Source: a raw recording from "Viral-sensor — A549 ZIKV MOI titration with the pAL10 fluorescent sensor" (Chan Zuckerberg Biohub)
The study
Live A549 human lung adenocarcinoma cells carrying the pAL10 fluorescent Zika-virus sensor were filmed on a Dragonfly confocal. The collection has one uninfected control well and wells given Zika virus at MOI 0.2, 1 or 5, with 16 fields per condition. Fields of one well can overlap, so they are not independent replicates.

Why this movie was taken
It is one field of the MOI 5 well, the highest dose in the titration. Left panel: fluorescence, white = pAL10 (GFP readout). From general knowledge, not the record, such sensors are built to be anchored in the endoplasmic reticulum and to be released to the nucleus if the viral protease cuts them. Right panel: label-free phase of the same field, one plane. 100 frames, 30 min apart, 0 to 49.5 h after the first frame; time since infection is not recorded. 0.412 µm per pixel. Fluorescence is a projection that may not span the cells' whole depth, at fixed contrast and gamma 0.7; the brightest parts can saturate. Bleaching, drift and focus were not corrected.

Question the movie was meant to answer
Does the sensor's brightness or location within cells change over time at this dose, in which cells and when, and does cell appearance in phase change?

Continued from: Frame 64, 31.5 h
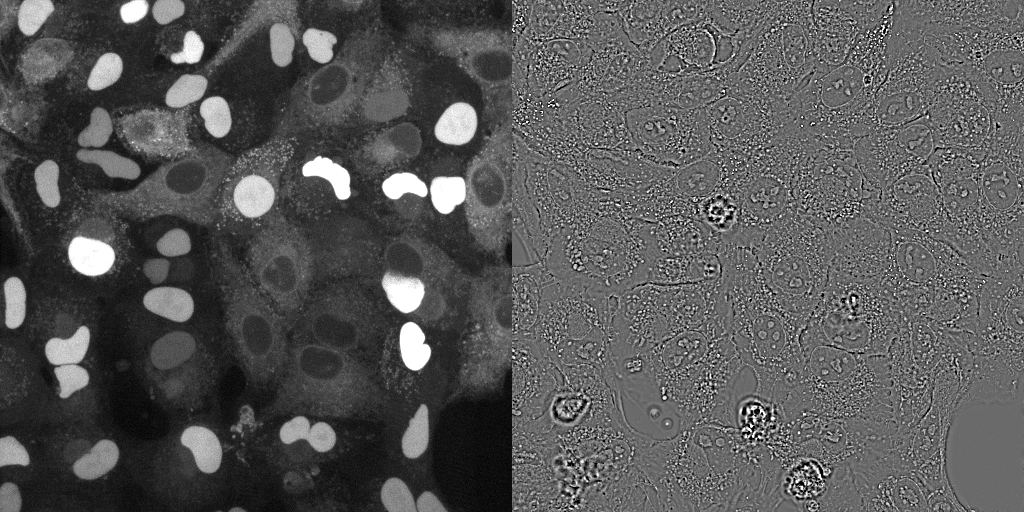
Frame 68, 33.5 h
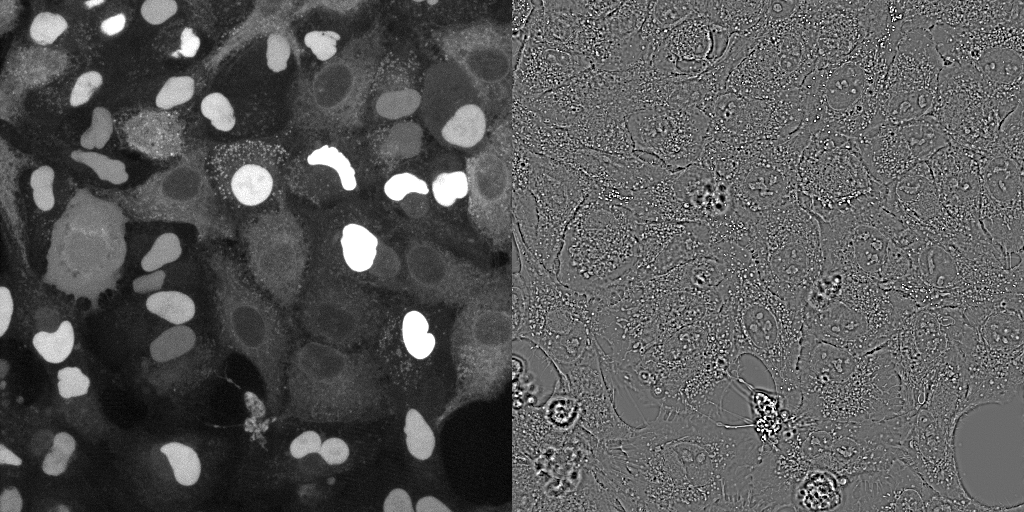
Sensor-converted cells lose nuclear reporter in more than one way. The very bright cell left of centre, which had a dim round zone beside its nucleus, holds its reporter firmly at 33 h; by 33.5 h the reporter fills a broad, still-spread cell and leaves only a faint nuclear outline. The plasma membrane therefore still retains reporter. Mitotic entry and early death both fit, since earlier cells that flooded took either path.

At upper right another bright nucleus leaks only partly. From 32.5 h it dims while its cytoplasm brightens, about 1.6-fold by 33.5 h, yet the nucleus keeps a sharp outline and the cell stays spread. A local break in the nuclear envelope is the probable cause. A third cell, mostly beyond the left edge, is flooded at 33 h and reduced to blebbing debris at 33.5 h, so it probably dies.

The very bright right-hand nucleus moves clear of its unconverted neighbour's by 32.5 h and its hazy edge sharpens, as overlap predicts. The lower of the two dim sisters fills its nucleus by about 33 h, following the upper. The central rimmed cells haze, darken and haze again together, as focus would cause, so they show no detectable protease activity.

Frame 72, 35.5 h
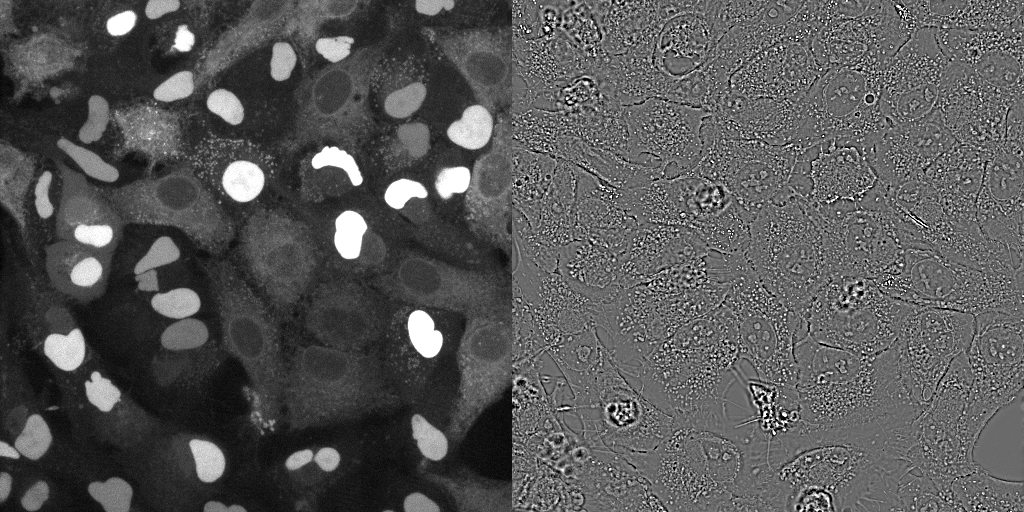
The flooded cell left of centre was entering mitosis, not dying. It rounds further at 34 h, is two separate lobes by 34.5 h, and by 35 h both daughters are respreading with reporter concentrating in small nuclei. Those nuclei are much brighter by 35.5 h, while some reporter remains in the cytoplasm. Nuclear import therefore recovers within about an hour, again probably reusing already freed reporter.

The partly leaking nucleus at upper right also recovers, but without dividing. Its cytoplasm returns to its earlier dimness by 35–35.5 h as the nucleus brightens again and becomes indented, so a transient envelope rupture has probably resealed and the escaped reporter been re-imported.

Two other converted cells, near the upper-left corner, do die. One nucleus has shrunk to a small fragment by 34 h as its cell becomes granular and blebbed; its reporter is gone by 34.5 h. The second shrinks and fades until it is lost by 35.5 h, leaving a blebbed body, consistent with apoptosis and membrane leakage.

The crescent-nucleus cell develops a ragged, retracted outline in phase but keeps its reporter. The scalloped nucleus at lower left gains small buds by 35 h without emptying. Several central cells remain rimmed and unconverted.

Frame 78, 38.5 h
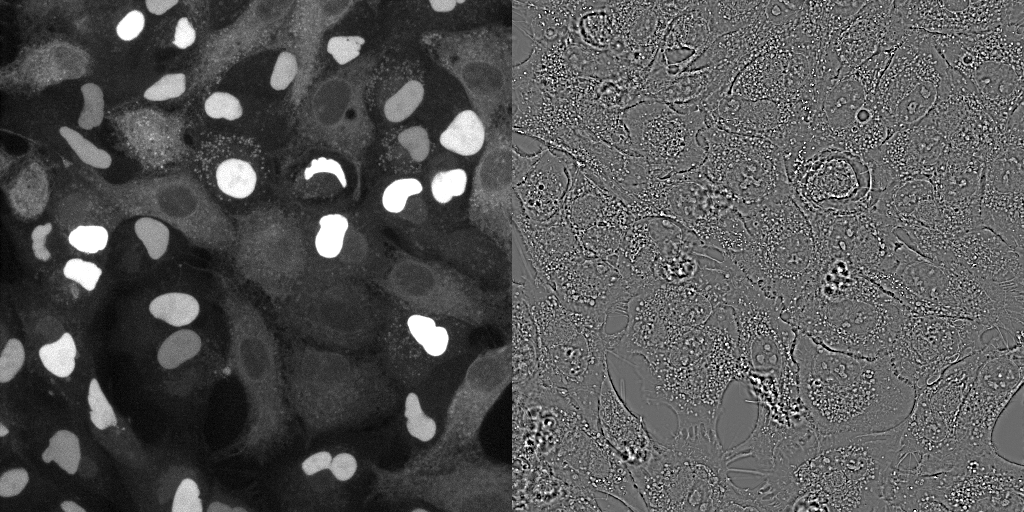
Nuclear import in the recently divided, converted cells is now nearly complete, while another converted cell dies. Between 35.5 and 37 h both daughters left of centre clear reporter from their cytoplasm into increasingly bright nuclei, probably mostly freed reporter reused after mitosis. A reporter cluster stays beside the lower daughter's nucleus, perhaps membrane-bound or aggregated.

Close by, the small, dim, angular nucleus of the lower daughter from the 30–31 h division disappears by 36 h as a blebbing body appears there in phase, and the body then persists as a compact corpse. Its sensor loss is therefore death, probably apoptosis with membrane leakage, about five hours after the cell was born; its brighter sister survives.

The crescent-nucleus cell pulls back from its neighbours, leaving a reporter-poor margin from about 36 h, and is compact and ringed in phase by 38.5 h. Its nucleus still holds reporter, so adhesion is weakening before nuclear rupture; later detachment or death is only a guess. The scalloped nucleus elongates with its narrow cell beside the reopening gap without emptying. Several central and right-hand cells stay rimmed and unconverted.

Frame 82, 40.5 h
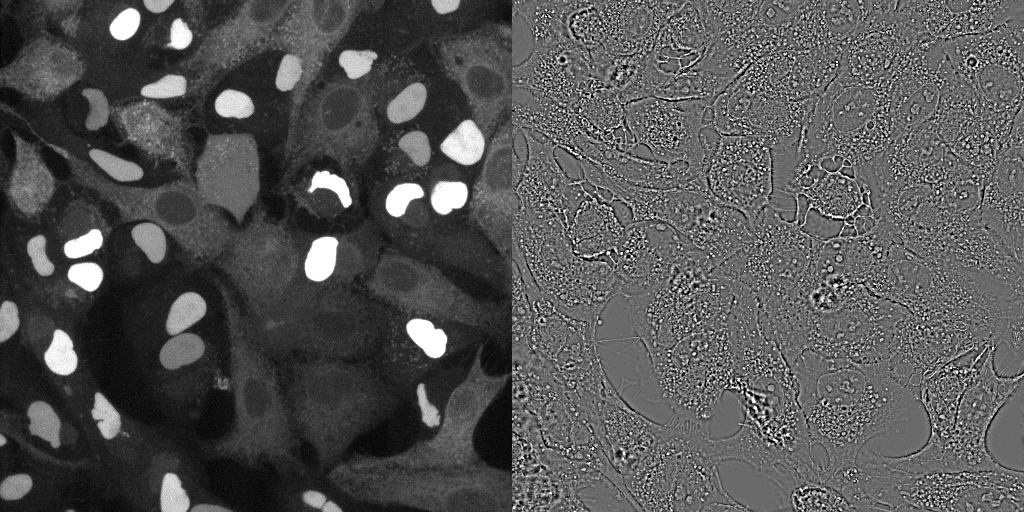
A converted cell left of centre, the formerly resistant granular cell, abruptly loses its nuclear barrier between 40 and 40.5 h. Until 40 h its reporter stays confined to a round nucleus surrounded by puncta; by 40.5 h it is diluted evenly through an intact, sharply bounded cell with no nuclear outline, as the cell draws in from retraction fibres. Most earlier floods like this became mitoses, and the absence of blebbing favours that, but death cannot yet be excluded.

The crescent-nucleus cell contracts further, held by branching tethers in phase, without emptying its increasingly lobed nucleus. The upper of the two daughters born at about 34.5 h begins a similar ragged retraction by 40.5 h, with a dim round zone beside its nucleus, perhaps virus-remodelled ER. At lower right, another converted nucleus narrows to a ragged strip as gaps open around it. Adhesion thus weakens in several converted cells before nuclear leakage. Several central and right-hand cells remain rimmed and unconverted.

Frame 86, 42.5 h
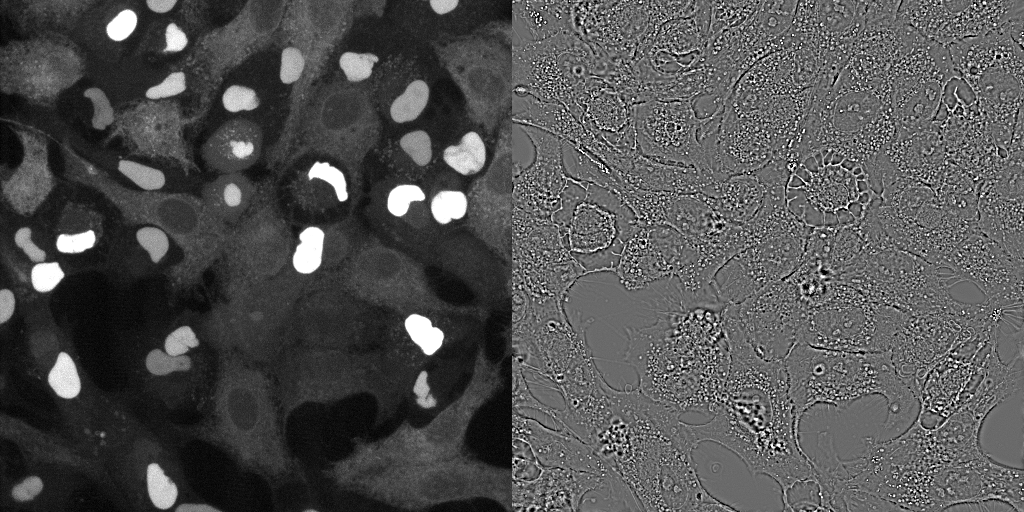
The flooded cell left of centre was in mitosis: it rounds at 41 h, cleaves into two lobes by 41.5 h, and by 42 h its daughters are concentrating reporter in small nuclei. Import continues at 42.5 h, but the upper nucleus is irregular, perhaps from uneven chromosome segregation or envelope re-formation.

The narrow cell with the scalloped nucleus dies. Its nucleus is compact at 41.5 h, breaks into a cluster of reporter-bearing bodies by 42 h as the cell blebs, and has lost nearly all signal by 42.5 h. This fits apoptosis followed by membrane leakage, after many hours of deformation without rupture.

Beside the large lower-left gap, two adjoining filled nuclei abruptly shrink and become lobed between 42 and 42.5 h as blebs appear and the gap widens. They belong to two cells, since the brighter converted early and the dimmer only at about 29–30 h. Their reporter stays confined, so contraction precedes leakage; early death is probable but unproven. The crescent-nucleus cell is now a compact body on radial tethers, yet also keeps its nuclear reporter. Several central cells remain rimmed and unconverted.

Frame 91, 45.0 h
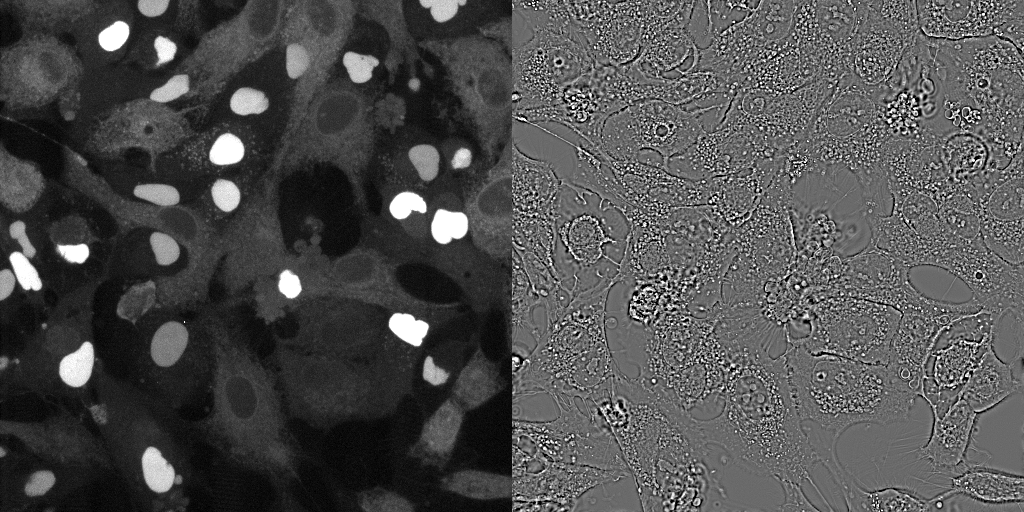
Converted cells are dying in quick succession, by more than one sequence. The crescent-nucleus cell holds its reporter until 44 h; by 44.5 h some lights up its cytoplasm and radial tethers, and by 45 h only blebs remain beside an emptied footprint. Hours of lost adhesion thus preceded nuclear leakage, then collapse within 30 minutes, probably apoptosis. The very bright cell below blebs by 45 h, but its shrunken nucleus still holds reporter.

Beside the lower-left gap, the brighter of the adjoining nuclei breaks into small bodies by 43.5 h and fades as its cell blebs, while the dimmer one, the late converter, relaxes into a smooth oval; its brief indentation was probably caused by its dying neighbour. Two more converted cells, at upper left and upper right, bleb and lose their reporter; another upper-right nucleus shrinks without emptying.

The recent daughters refill, and the irregular upper nucleus rounds out. At lower right, sensor-bearing cells retract; one rounds at 44 h and is two-lobed by 44.5 h, probably dividing. Several central cells stay rimmed and unconverted.

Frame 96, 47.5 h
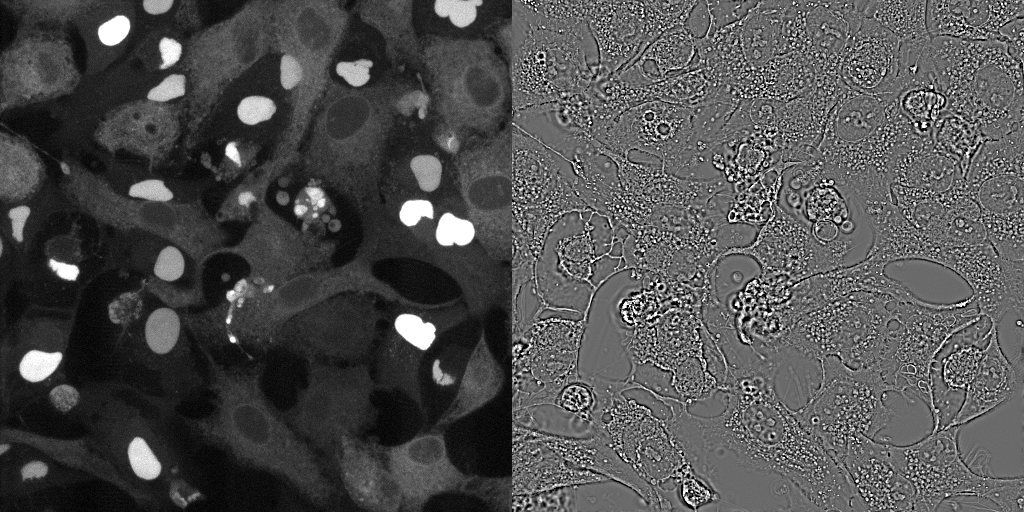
Apoptosis now takes a pair of converted cells almost together. The two bright neighbours left of centre are sisters from the 40–42 h mitosis, so the formerly resistant granular cell's line ends here. At 46.5 h both nuclei are still smooth and filled, but the lower cell has already pulled in and is blebbing in phase. By 47 h both cells bleb and both nuclei have shrunk sharply, and by 47.5 h their reporter is breaking up; contraction again comes before nuclear collapse. In other work sister cells often die close together because they inherit similar levels of apoptosis regulators; shared viral load could do the same.

The very bright cell below centre loses its nucleus by 45.5 h and scatters reporter-bearing bodies, which then gather along an adjoining cell's margin. The crescent-nucleus corpse shows one bright body at 45.5 h and a cluster by 46 h, so its reporter was not simply lost at 45 h; the fragments had probably moved out of the imaged depth, a caution for other apparent losses. The shrunken upper-right nucleus also breaks up and fades.

At lower right, a rounded sensor-bearing cell respreads with a rimmed, dim nucleus, consistent with completed division without detectable conversion. Several central cells likewise stay unconverted.

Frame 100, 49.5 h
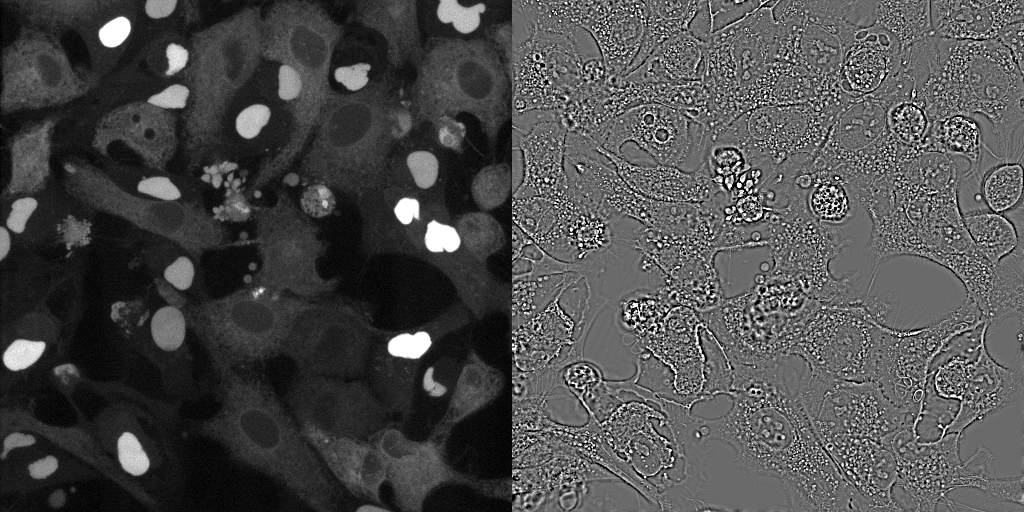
A converted cell near the left edge, the retracting daughter born at about 34.5 h, repeats the crescent cell's death sequence after some eight hours of retraction. Its bright, shrunken nucleus holds most reporter through 48 h beside a dim round zone; by 48.5 h reporter also enters its cytoplasm and tethers. By 49 h its signal has collapsed, and by 49.5 h only a blebbed cluster remains. The nuclear barrier thus fails shortly before disintegration, probably by apoptosis.

The dying pair left of centre retains condensed reporter until 49 h, then has it dispersed among many blebs by 49.5 h, so nuclear breakdown continues well after blebbing begins.

At the right edge, an unconverted cell draws in at 49 h, its reporter excluded from a central bar where chromosomes would align, and is two rounded daughters by 49.5 h.

The movie ends with converted, dying and unconverted cells side by side. Rimmed central cells still show no detectable protease activity, whether uninfected, restricting replication or simply late, while many converted cells remain attached with filled nuclei.

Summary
The pAL10 sensor reports probable Zika protease activity by moving from the ER to the nucleus. At 0 h it forms an ER mesh and nuclear rim in nearly every A549 cell, and through 9.5 h the cells migrate and divide without detectable conversion. Between about 10 and 14 h nuclei begin to fill while cytoplasmic mesh fades. By 17.5 h roughly two thirds of cells are converted, and others follow late: a granular cell at 26–28 h, dim cells at 29–33 h. Many converted nuclei become notched, lobed or crescent-shaped, probably pressed by virus-remodelled ER. Some converted cells still divide (17.5–19.5, 24–26, 30–31.5, 33.5–35.5 and 40–42 h), spilling reporter and then re-importing it into daughter nuclei. Converted cells start dying at about 20 h, probably by apoptosis, with shrinking or fragmenting nuclei, blebbing and usually reporter loss; deaths cluster again after 42 h. At 49.5 h corpses, attached converted cells and rimmed, unconverted cells remain side by side.

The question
The movie answers this clearly for this field, but only partly for dose and cause. Sensor location changes in most cells: rimmed at 0 h, mostly nuclear by 17.5 h and more sharply so at 28.5 h. Saturation and uncorrected focus prevent quantifying total brightness. Cells convert asynchronously, and starting sensor brightness does not predict when. In phase, early converted cells look healthy; blebbing corpses appear from 20 h, then retraction and gaps. Two uninfected fields, sampled over the same 49.5 h, kept rimmed nuclei and gathered no blebbing corpses, so imaging alone is an unlikely cause. In one MOI 0.2 field a single nucleus stayed filled, from 16.5 h or earlier until 33.5 h, and a blebbing corpse took its place by 34.5 h. This fits a dose effect and a link between conversion and death, but a few fields without a viral marker cannot prove either.

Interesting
1. Converted cells still divide, and daughters refill their nuclei within one to two hours, so a sudden loss of nuclear signal need not mean death. Yet the last four of these divisions each lost at least one daughter before the end, between about two and fifteen hours after birth. I am confident of the divisions; whether mitosis hastens death is open. A chromatin marker, plus a protease inhibitor added at mitosis, would separate re-import from new cleavage.

2. Rimmed cells persist beside converted ones, some still divide late, and two probable sisters converted about two hours apart. Rimmed cells could be uninfected, protected by interferon or late; I am confident they persist, but not why. Endpoint staining for viral NS3 or dsRNA, and blocking JAK–STAT signalling, would distinguish these.

3. Nuclear barriers fail in different ways. Two cells retracted for about eight hours before leaking, then collapsed within about 30 minutes, so adhesion loss may come first in some deaths. One nucleus leaked partly at 32.5–33.5 h and recovered by 35.5 h without dividing, probably a resealed rupture. I am moderately sure, as few cells show it. Lamin, ER and caspase-3 reporters, with and without a caspase inhibitor, would test the order.

